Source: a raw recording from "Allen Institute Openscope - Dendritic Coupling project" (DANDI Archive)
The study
The authors image calcium in awake, head-fixed mice, free to run on a wheel, to ask whether coupling between distal apical dendrites and cell bodies of pyramidal neurons depends on how well visual input matches predictions. Mice are habituated to Gabor-patch sequences and natural movies, whose patterns are violated in later sessions.

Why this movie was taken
It is one excerpt of many recordings, not chosen for what it shows, and has no violations. Male mouse 660986 (Rbp4-Cre;Camk2a-tTA;Ai93, 79 days old), lateromedial visual area; layer 5 pyramidal neurons express GCaMP6f (brighter when calcium rises). Two planes were recorded together by two-photon: left, nominal 19 µm, aimed at apical dendrites; right, nominal 381 µm, aimed at cell bodies. A bright cell can ghost at the same spot in the other panel. Blank screen 0 to 9.8 s, then Gabor sequences to the end (four 0.3 s images, 0.3 s blank, every 1.5 s). The mouse runs throughout (2.1 s means 25 to 39 cm/s). 160 frames over 42.55 s, about 0.27 s apart, each averaging 3 raw frames (11.2 Hz), so faster changes are blurred. Motion-corrected and denoised by the authors; fixed contrast set separately per panel, gamma 0.7. Scale not recorded; the picture may be rotated or mirrored.

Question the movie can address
How, if at all, does calcium signal in each plane vary over time, during the blank screen and the Gabor sequences?

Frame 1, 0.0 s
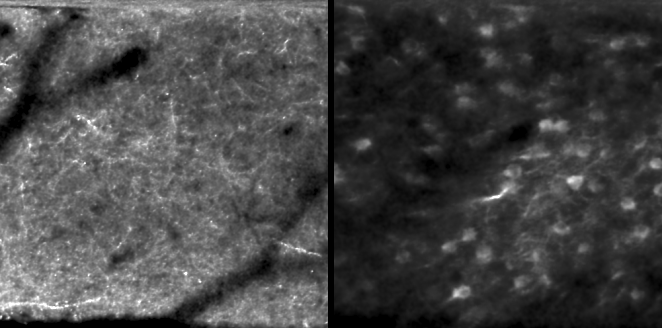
Layer 5 pyramidal neurons in this higher visual area span the cortical depth: cell bodies lie deep, and each sends an apical dendrite toward the surface, where it branches into a tuft. Deep inputs act near the soma, while the tuft receives much of the long-range feedback. From other work, spikes at the soma open calcium channels and can backpropagate, while tufts can also generate local NMDA or calcium spikes, so the two compartments can be coupled or act apart. GCaMP6f reports the resulting calcium rises, outlasting the spikes by hundreds of milliseconds. The experiment will ask how both compartments behave as a blank screen gives way to repeated Gabor sequences.

The mouse is now running before a blank screen, so any activity is spontaneous or related to running and arousal. In the shallow plane, fine processes and puncta form a dense mesh around unlabelled blood vessels, with a few brighter stretches that are probably dendrites. In the deep plane, scattered somata are visible, several with dim centres consistent with nuclei that exclude the sensor, among thin neurites. One bright neurite appears to reach a soma. A single frame cannot separate active calcium from strong expression, nor match tufts to their somata.

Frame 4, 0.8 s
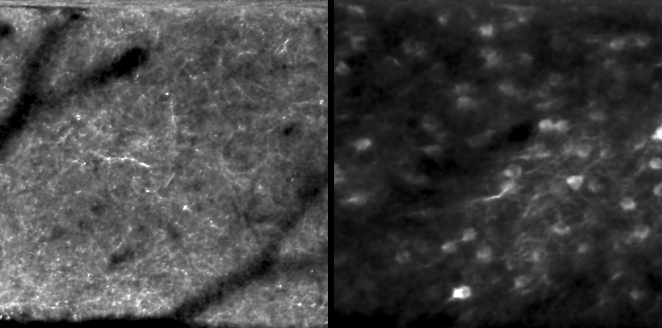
Individual neurons and a broad set of tuft branches have brief calcium transients in the recording's first second, while the screen is blank. No Gabor is present to drive them, though what the mouse saw before the recording began is unknown, so a carry-over or a response to the screen going blank cannot be excluded. In the shallow plane, one dendritic stretch lights up within about 0.3 s, peaks near 0.5 s along with short segments close by, and is already dimming. Those neighbours may belong to the same tuft. The dendrite along the lower margin brightens further, and a forked branch there joins it at 0.5 s, before both fade by 0.8 s; the one beside the lower vessel fades throughout. Their brightness was mostly active calcium rather than strong expression.

In the deep plane, one soma brightens sharply by 0.3 s and starts to decline by 0.8 s, and another at the edge of the field lights up later. Both probably fired short bursts of spikes. The bright neurite fades over the same time. Most other somata hold steady, so running has not recruited the population together. Tuft and soma events overlap in time, but nothing here shows that they belong to the same cells.

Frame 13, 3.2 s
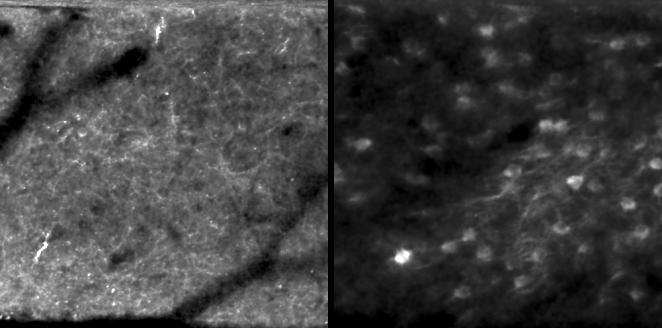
Spontaneous activity keeps passing from one cell or branch to another, still with no visual stimulus. In the deep plane, the soma active earlier falls back to a dim ring by 1.6 s, fitting calcium clearance after a short burst. A second soma peaks at 1.1 s and fades within about a second. The neurite brightens again at 2.1 to 2.4 s and then dims, so its calcium comes in repeated events. By 3.2 s a previously faint, ring-shaped soma has become the brightest cell, probably through a strong spike burst.

In the tuft plane, the earlier dendrite is quiet by 1.1 s. A branch beyond the vessel tip turns on between 2.1 and 2.4 s and stays bright through 3.2 s with no obvious soma partner, perhaps because its soma lies outside the imaged plane or the event is local. Another dendrite lights up at 3.2 s together with the bright soma. Its different shape and offset position argue against a ghost; the two could belong to one coupled neuron, but one coincidence cannot show that.

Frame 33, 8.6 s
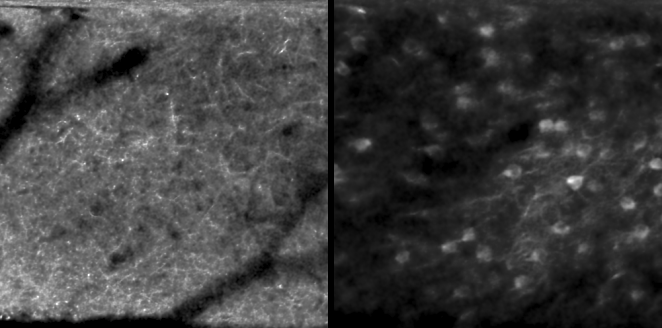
A second spontaneous tuft event spreads across several branches at 4.3 s, and then both planes fall quiet while the mouse keeps running before the blank screen, so locomotion alone is not holding these neurons in a high-calcium state. A curved dendrite starts at 4.0 s; by 4.3 s it is bright with at least half a dozen other stretches scattered between the vessels, and nearly all are dim by 4.5 s. No deep soma surges with them. They may be parts of one broad tuft whose soma lies outside the imaged plane, or several neurons sharing input, and they show that tuft branches can ignite together without a Gabor.

The soma that fired at 3.2 s is clearly dimmer by 4.0 s and sinks over several seconds to a faint ring. The dendrite that lit up with it is already dark by 4.0 s. This does not rule out a shared neuron, because calcium signals in layer 5 dendrites are faster than in somata (PMC6974354), but the pairing remains unproven. The branch beyond the vessel tip stays bright to 4.0 s and fades by 5.1 s. In the deep plane, one soma brightens at 5.1 s and is dim by 5.9 s, with no obvious tuft partner. Several somata stay steadily bright, suggesting strong expression or high resting calcium rather than discrete bursts.

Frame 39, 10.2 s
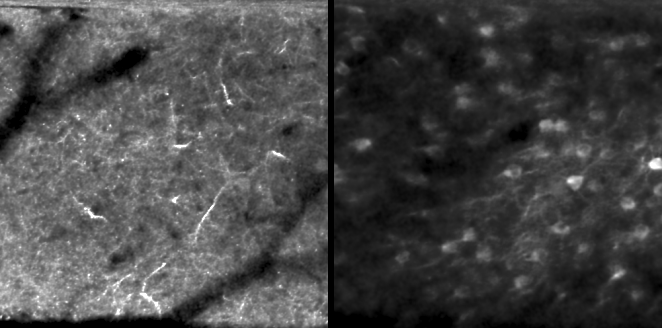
The tuft plane switches abruptly from near silence to a widespread event just after the first Gabor images appear at 9.8 s. At 9.9 s it is still quiet, but by 10.2 s at least half a dozen dendritic stretches, scattered between the vessels and down to the lower margin, light up together. The delay fits a visual response plus sensor rise time, but one onset cannot exclude a spontaneous coincidence. The branches could come from several neurons sharing input, or from one broad tuft crossing the plane in pieces, invaded by a dendritic calcium spike or backpropagating spikes.

In the deep plane, only one soma, at the field's edge, brightens clearly at 10.2 s; it may belong to one of these tufts, but most other somata stay unchanged. Before the Gabors, another soma and its attached process flared at 9.1 s, peaked near 9.4 s and faded, probably a spontaneous burst, with only faint short tuft segments active alongside.

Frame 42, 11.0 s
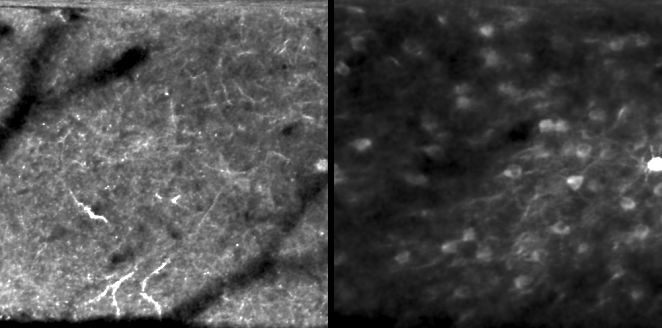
The widespread tuft event splits into two groups with different time courses, which weakens the idea of one tuft rising and falling as a unit and favours several neurons or independently active branches. The long straight dendrite and several shorter stretches nearer the upper vessel hold through 10.4 s, then fade together by 11.0 s. The dendrite farther to the side, a small nearby pair and the forked branches at the lower margin persist, and surge between 10.7 and 11.0 s. New spikes or a dendritic calcium spike probably renewed their calcium, perhaps driven by later Gabors in the sequence, though one sequence cannot show stimulus preference.

In the deep plane, the edge soma surges over the same step, and its proximal dendrites now stand out, as expected from a strong burst invading them. It could supply the persistent tuft group, but shared timing is the only link. The round spot at its matching position in the tuft plane is probably its ghost. Most other somata remain unchanged.

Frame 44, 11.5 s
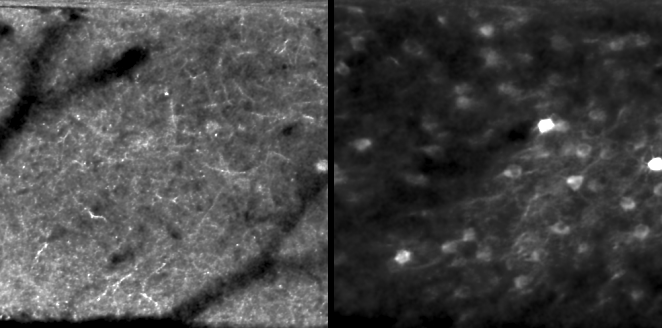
Activity passes to new cells as the first Gabor sequence ends, and one soma repeats an earlier pairing with a tuft branch. Two deep somata that were dim or moderate at 11.0 s brighten sharply by 11.2 s, and both remain bright at 11.5 s. One lies beside the dark vessel; the other is the ring-shaped soma that fired at 3.2 s. Each probably fired a burst. The rise precedes the second sequence, due at about 11.3 s, so late images of the first, its offset or spontaneous firing could explain it. The vessel-side soma's immediate neighbour barely changes, so recruitment is cell by cell.

In the tuft plane, the short dendrite that lit up with the ring-shaped soma at 3.2 s flashes again at 11.2 s and is already dimming. It was dark between these events, and so was the soma's burst firing, so the same tuft branch and soma have now risen together twice, once without a stimulus. That makes one coupled neuron likely, though only tracing could prove it. The persistent tuft group decays through 11.2 s and is much dimmer by 11.5 s, while the edge soma stays bright as its proximal dendrites fade. Faster calcium signals in thin branches could explain this even within one neuron, so it does not show uncoupling.

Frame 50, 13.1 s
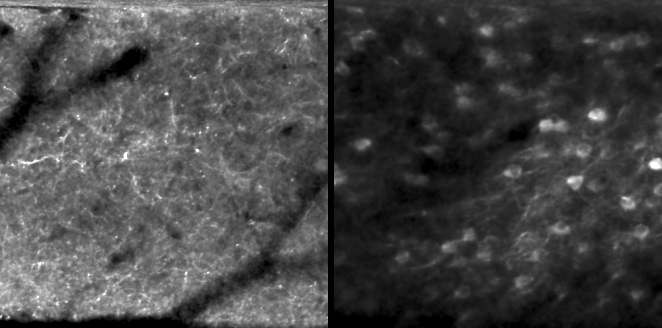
Different neurons and dendrites take over during the second Gabor sequence, so the two sequences do not simply replay one response. In the tuft plane, branches on the side opposite the upper vessel flash at 11.8 s. By 12.0 s a stronger group lights up around that vessel, on both sides and beyond its tip. It stays bright at 12.3 s, dims by 12.6 s and is mostly gone at 12.8 s. No deep soma surges strongly with it, so its soma may lie outside the imaged plane, or the tuft may have generated local calcium spikes.

In the deep plane, the two recently active somata dim, fitting clearance after their bursts, while the edge soma stays bright. A neurite beside another soma, distinct from the long one active at the start, flares briefly at 12.6 s. At 13.1 s, about 0.3 s into the third sequence, a faint soma brightens sharply, another more modestly, and a short process beside a corner soma lights up, alongside a new long tuft dendrite and several mid-field tuft segments. This delay fits visual responses, but their shared timing does not establish coupling.

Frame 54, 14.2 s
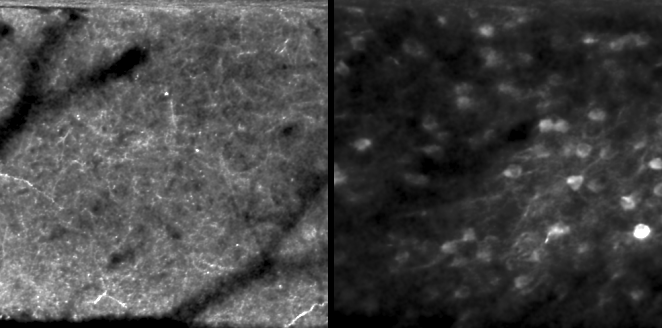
Activity in the third Gabor sequence moves through successive neurons: the tuft plane is most widely active early, and the brightest soma comes at the end. At 13.4 s, about 0.6 s into the sequence, the long tuft dendrite and scattered mid-field segments are lit together; most are gone by 13.6 s. The deep soma that fired near onset peaks at 13.4 s and fades by 13.9 s, again fitting faster signals in thin branches. The short process beside the corner soma fades over the same time. A short deep neurite flares at 13.4 to 13.6 s, then a process and part of a soma it touches light up at 13.9 s. One ring-shaped soma rises slightly at 13.9 s and surges at 14.2 s until its dim centre disappears, probably through strong firing.

In the tuft plane, a corner dendrite beyond the lower vessel is faint at 13.9 s and bright at 14.2 s, closely matching that soma, and two other dendritic stretches join it, one on the far side. This makes a shared neuron plausible but unproven; the faint haze at the soma's matching position is probably its ghost. The rise began near the last image, but one occurrence cannot separate a visual response from spontaneous firing.

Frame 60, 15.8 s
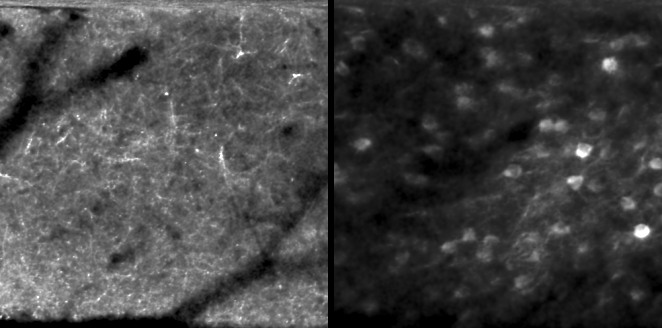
The population falls quiet early in the fourth Gabor sequence and becomes active again late in it. The tuft plane loses the corner dendrite by 14.7 s and shows little clear activity at 15.0 s. The strongly firing deep soma dims, rebrightens at 15.3 to 15.5 s and eases again, probably reflecting renewed spiking. Its two surges fall late in successive sequences, hinting at stimulus timing, though two occurrences are too few to establish it.

The corner dendrite does not rejoin the second surge, weakening that pairing unless coupling varies from burst to burst. A far-side dendrite reappears with both surges, but lies far from the soma laterally, so shared input is a plausible alternative to a shared neuron.

Two other somata brighten sharply at 15.5 s, and separate tuft branches follow by 15.8 s, beyond the upper vessel and nearer the plane's centre. The fifth sequence is only just starting, so its first image is unlikely to explain them.

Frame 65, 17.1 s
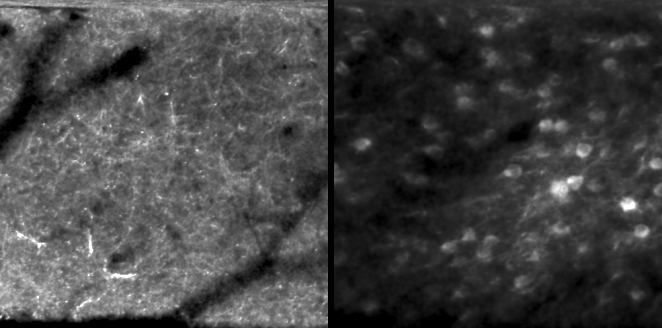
The fifth Gabor sequence drives no broad shared onset response: activity passes through single cells, then a new group ignites near its end. One small structure does repeat its timing. The short process beside the corner soma lights at 16.1 to 16.3 s, about 0.3 s after onset, as it did in the third sequence, which hints at a response to the first image. In the tuft plane, the branches active at 15.8 s fade by 16.3 s. One deep soma beyond the dark vessel rises at 16.1 s, peaks at 16.3 s and is dim by 17.1 s, with no strong tuft partner. The ring-shaped soma that surged late in the third and fourth sequences does not fire here, so if a late image drives it, it does so unreliably.

A tuft dendrite near the lower margin starts faintly at 16.9 s. By 17.1 s it and several neighbours are bright, while two deep somata surge, one barely distinguishable before and probably slightly out of focus. The dendrite's head start could reflect a local dendritic event, or simply a faster signal in a thin branch than in a soma. The timing fits the late images, but shared input to separate neurons explains it as well as coupling.

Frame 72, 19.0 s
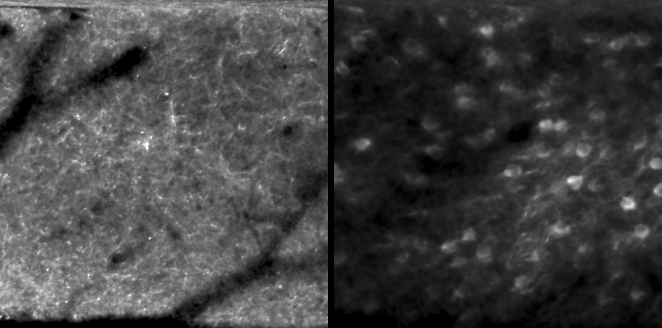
Neurons recruited late in the fifth Gabor sequence wind down, and the sixth, due at about 17.3 s, brings only brief, small events. The soma that surged at 17.1 s peaks at 17.4 s, with short proximal dendrites visible, stays strong at 17.7 s, then fades until its darker interior returns, as expected when firing slackens and calcium clears. The blurred soma dims sooner. The tuft group is partly gone by 17.4 s and nearly gone by 17.7 s, fitting faster signals in thin branches; the faint spot beside the lower vessel at 17.4 s is probably the bright soma's ghost.

At 17.7 s tuft branches below the upper vessel flash alongside two short deep processes. One is the process beside the corner soma, now firing about 0.3 s after onset for the third time, which makes a response to the first image likely for that structure. The wider tuft event is much smaller than the one after the first onset, so that burst is not reproduced. All are dim by 18.2 s, when other tuft segments and two somata brighten modestly. At 19.0 s, just after the seventh sequence starts, a compact tuft cluster lights up and an edge soma brightens, without proof that they are linked.

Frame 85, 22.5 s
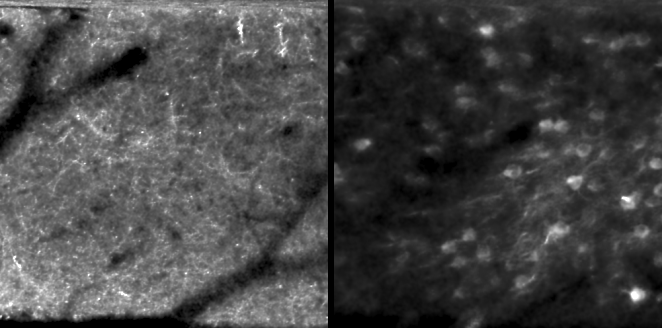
Activity stays sparse through the seventh and eighth Gabor sequences, then several neurons and tuft branches become active together about 0.7 s into the ninth, due at 21.8 s. The process beside the corner soma fires again at 19.3 s, about 0.5 s into the seventh sequence, but not in the eighth or ninth, so its response is well timed yet intermittent. The ring-shaped soma that surged at 14.2 and 15.3 s fires again by 20.1 s, once more as a sequence ends, and is dim by 20.9 s. The far-side tuft dendrite that joined its earlier bursts stays dark, so either they are separate neurons or this smaller burst failed to invade the tuft.

Another soma brightens at 20.9 s, peaks near 21.1 s and declines, while a short neurite flares at 20.9 s and fades faster. One tuft dendrite is active at 19.5 s, again with that soma at 20.9 to 21.4 s, then more strongly at 22.5 s while the soma keeps fading, which weakens their pairing.

By 22.5 s a second dendrite beside it, vessel-side branches and lower-margin segments join. Deep down, a previously dim soma surges, and bright processes stand out against two others, possibly crossing dendrites. One of these also lit at 13.9 and 19.3 s. Shared input or coupling could explain this.

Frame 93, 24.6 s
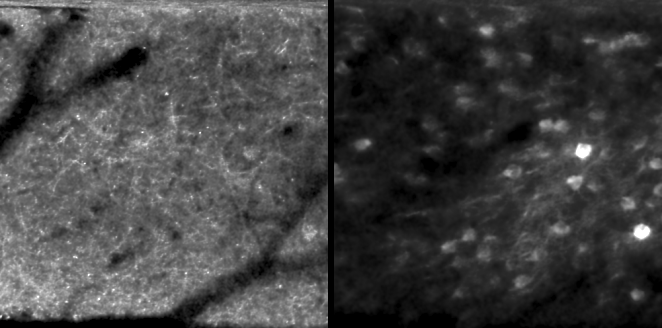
Two layer 5 neurons now fire strongly together while the tuft plane is almost silent, the clearest mismatch between planes so far. They are the same two somata that were bright together at 15.5 s, and again they peak as a sequence ends, here the tenth. Both are dim at 23.8 s, brighten by 24.4 s and fill in their dim centres by 24.6 s. One has now surged late in four sequences, which makes drive by a late image or by the offset more plausible than chance, although most sequences fail to fire it. The round shapes at their positions in the tuft plane are probably ghosts. The far-side dendrite that joined that soma at 14.2 and 15.5 s stays dark. In V1 layer 5 neurons, about 40% of somatic events fail to reach the distal tuft (PMC6974354), so failed invasion is possible, as is a tuft outside the imaged field.

Beforehand, the ninth-sequence group winds down. The edge soma peaks at 22.7 s and fades over about two seconds, while the bright processes beside the two others have dimmed by 23.3 s. Other tuft branches flash at 23.0 to 23.3 s, too early to reflect the tenth sequence. More follow at 23.8 s, near the upper vessel and at the margins, as one deep soma briefly brightens; that timing could be visual or spontaneous.

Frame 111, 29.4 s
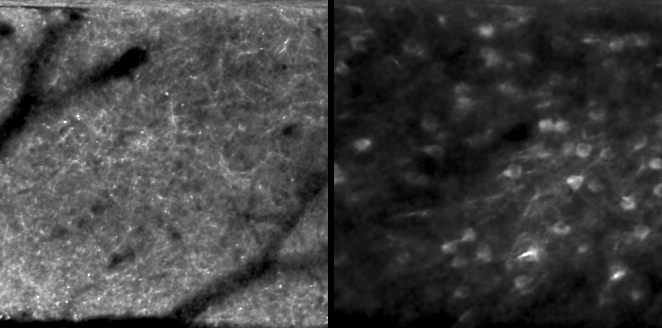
Activity becomes sparse through sequences eleven to thirteen, and most of it is in short neurites rather than whole somata, so repeated Gabors are not building up a population response. The two strongly firing somata stop bursting: both are dim rings again by 25.4 to 26.2 s, as calcium clears. The round shape near the lower vessel in the tuft plane vanishes with its soma, supporting the ghost reading.

In the deep plane, a short process beside a soma flares at 25.4 s, as it did at 20.9 s, and is gone by 26.2 s. A thin neurite, well away from the stretch that flared at the start of the recording, brightens from 27.0 s, peaks at 27.3 s and fades by 28.6 s. At 28.6 s tuft segments light up, and by 28.9 s three separated ones are bright together, including a curved fork beside the lower vessel. No deep partner appears, suggesting one tuft with its soma outside the plane, or shared input.

By 29.4 s they are dark. Two deep structures are bright, each with a soft halo. One process began at 29.2 s, before the fourteenth sequence at 29.3 s, so that onset did not trigger it. The other, at 29.4 s, lies where a soma and its process flared at 5.1 and 9.4 s, so it is probably the same cell firing again, too soon after onset to be a response.

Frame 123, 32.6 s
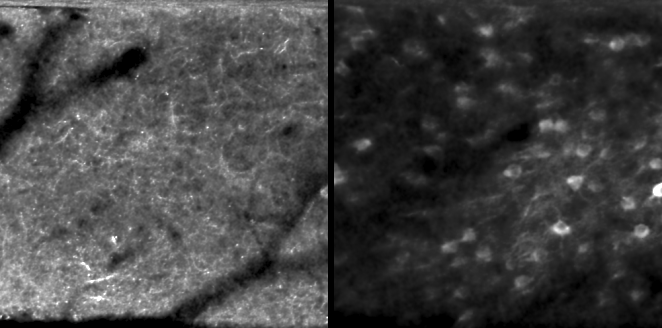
The two somata that fired together at 15.5 and 24.6 s do so again late in the fourteenth Gabor sequence, and the tuft plane otherwise stays nearly silent until the sixteenth. A deep process flares at 30.0 s and is dim by 30.5 s, fitting fast signals in thin dendrites. One soma of the pair brightens at 30.5 s; the other starts then, fills its dim centre by 30.8 s and recedes to a ring. Their rise precedes the fifteenth onset, due at 30.8 s, and keeps to the late phase of their earlier joint bursts. The far-side tuft dendrite lights at 30.8 s with the stronger soma, as at 14.2 and 15.5 s, which favours a shared neuron despite their lateral distance. The haze at the soma's position is probably its ghost.

The process beside the corner soma, quiet since the seventh sequence, fires in the fourteenth, fifteenth and sixteenth, at 29.7, 31.0 to 31.3 and 32.6 s. It has now fired seven times, always beginning about 0.2 to 0.5 s after an onset, good evidence for a visually driven dendrite or cell.

A soma at one edge flares at 31.6 s, and a ring-shaped soma brightens from 32.1 s with thin processes visible. At 32.6 s, about 0.3 s after the sixteenth onset, several lower-margin tuft branches and an opposite-edge soma ignite together. That delay fits a visual response, with shared input at least as plausible as coupling.

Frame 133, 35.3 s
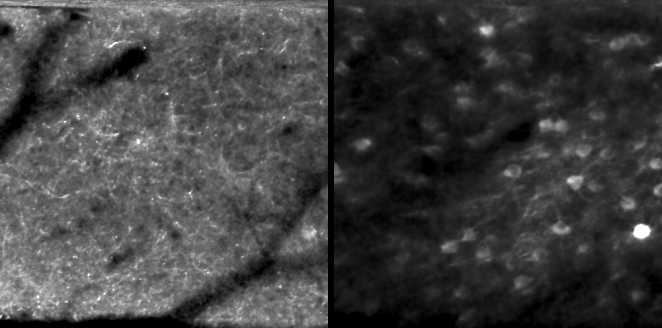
The tuft response to the sixteenth Gabor sequence widens before it fades, and then a familiar soma and tuft branch fire together. At 32.9 s the lower-margin branches peak, and the forked branch beside the lower vessel and two short segments join them. Those three segments are the ones that lit together at 28.9 s, so they probably belong to one tuft or share an input. The lower-margin group is fading by 33.2 s and nearly all are dark by 33.5 s, while the edge soma clears more slowly.

The ring-shaped soma dims, then surges by 33.7 s with thin processes visible above and below it, and recedes by 34.5 s. This is probably a second burst. It is already strong around the seventeenth onset, due at 33.8 s, so that sequence's first image cannot explain it, and the imaged tufts stay quiet.

By 34.5 s, two other somata brighten. One is the soma that surged late in five earlier sequences; this time it fires mid-sequence, so its timing is a tendency rather than a rule, and it remains intensely bright through 35.3 s, probably through sustained firing. The far-side dendrite lights with it, now in four of six bursts, and dims first, as expected if the soma sometimes invades this tuft; shared input remains possible. A dendrite beside the upper vessel's tip is also active. The round patch at the strongest soma's position is probably its ghost.

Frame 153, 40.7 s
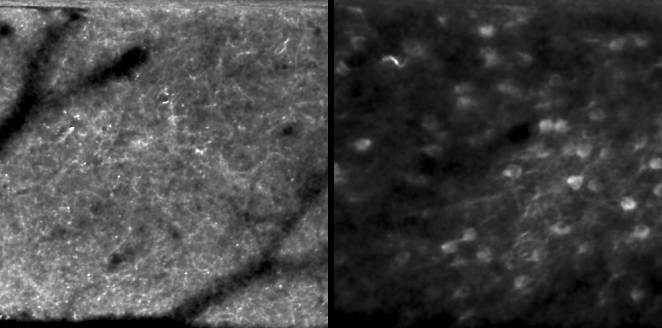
Activity again passes through a few neurons at a time across sequences eighteen to twenty-one. The strongest soma has regained its dim centre by 36.1 s and is a modest ring by 37.2 s, as firing slackens and calcium clears. The matching patch in the tuft plane disappears, supporting the ghost reading.

The far-side dendrite is dark by 36.1 s. The one beside the upper vessel's tip dims by 35.6 s, then brightens again with a second branch that meets it, peaks higher at 36.7 s and fades by 37.7 s. It has therefore had two events, not one prolonged signal. The second peaks with a soma that surges at 36.4 to 36.7 s, the same one that fired at 15.5, 24.6 and 30.5 s, and again late in its sequence. That soma's earlier bursts had no such tuft partner, so the link is weak, but its late timing has now held in all four strong bursts, none of them during the blank.

In the deep plane, neighbouring somata brighten in turn, one peaking at 35.9 s and another at 36.4 s, and two widely separated somata at 38.0 s, each without a comparable tuft event. Another soma surges from 39.6 s, before sequence twenty-one begins at 39.8 s, so that onset did not trigger it. At 40.4 s a curved deep neurite and several short tuft segments peak together, and both are fading at 40.7 s; their shared timing does not establish coupling.

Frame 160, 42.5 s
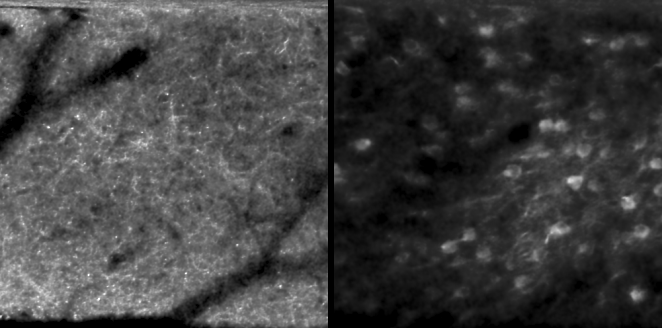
Activity in the twenty-second Gabor sequence, due at about 41.3 s, stays confined to a few cells and processes, as in most earlier sequences. The curved deep neurite and the tuft segments seen at 40.7 s fade by 41.2 s. At 41.7 s, a small tuft cluster and a segment beside the lower vessel flash and are mostly gone by 42.0 s.

In the deep plane, one edge of a soma brightens at 41.7 s while the rest of the cell changes less, probably because an active dendrite crosses or leaves it there. A process and part of the soma it touches brighten from 42.0 s and peak at 42.3 s. The same process lit at 13.9, 19.3 and 22.5 s, yet stayed dark when that soma fired hardest at 32.4 and 33.7 s, so it is probably another neuron's dendrite crossing it. A third soma, the one that surged at 22.5 s, ignites at 42.5 s, while the imaged tufts are quiet.

Across the movie, the tuft event after the first onset is the largest, covering nearly twice the area of any other, but smaller group events also occur during the blank (0.3 and 4.3 s). One deep process and a late-firing soma show repeatable stimulus timing. Two soma and tuft-branch pairs rise together repeatedly, which suggests coupling without proving it, because identities were not traced.

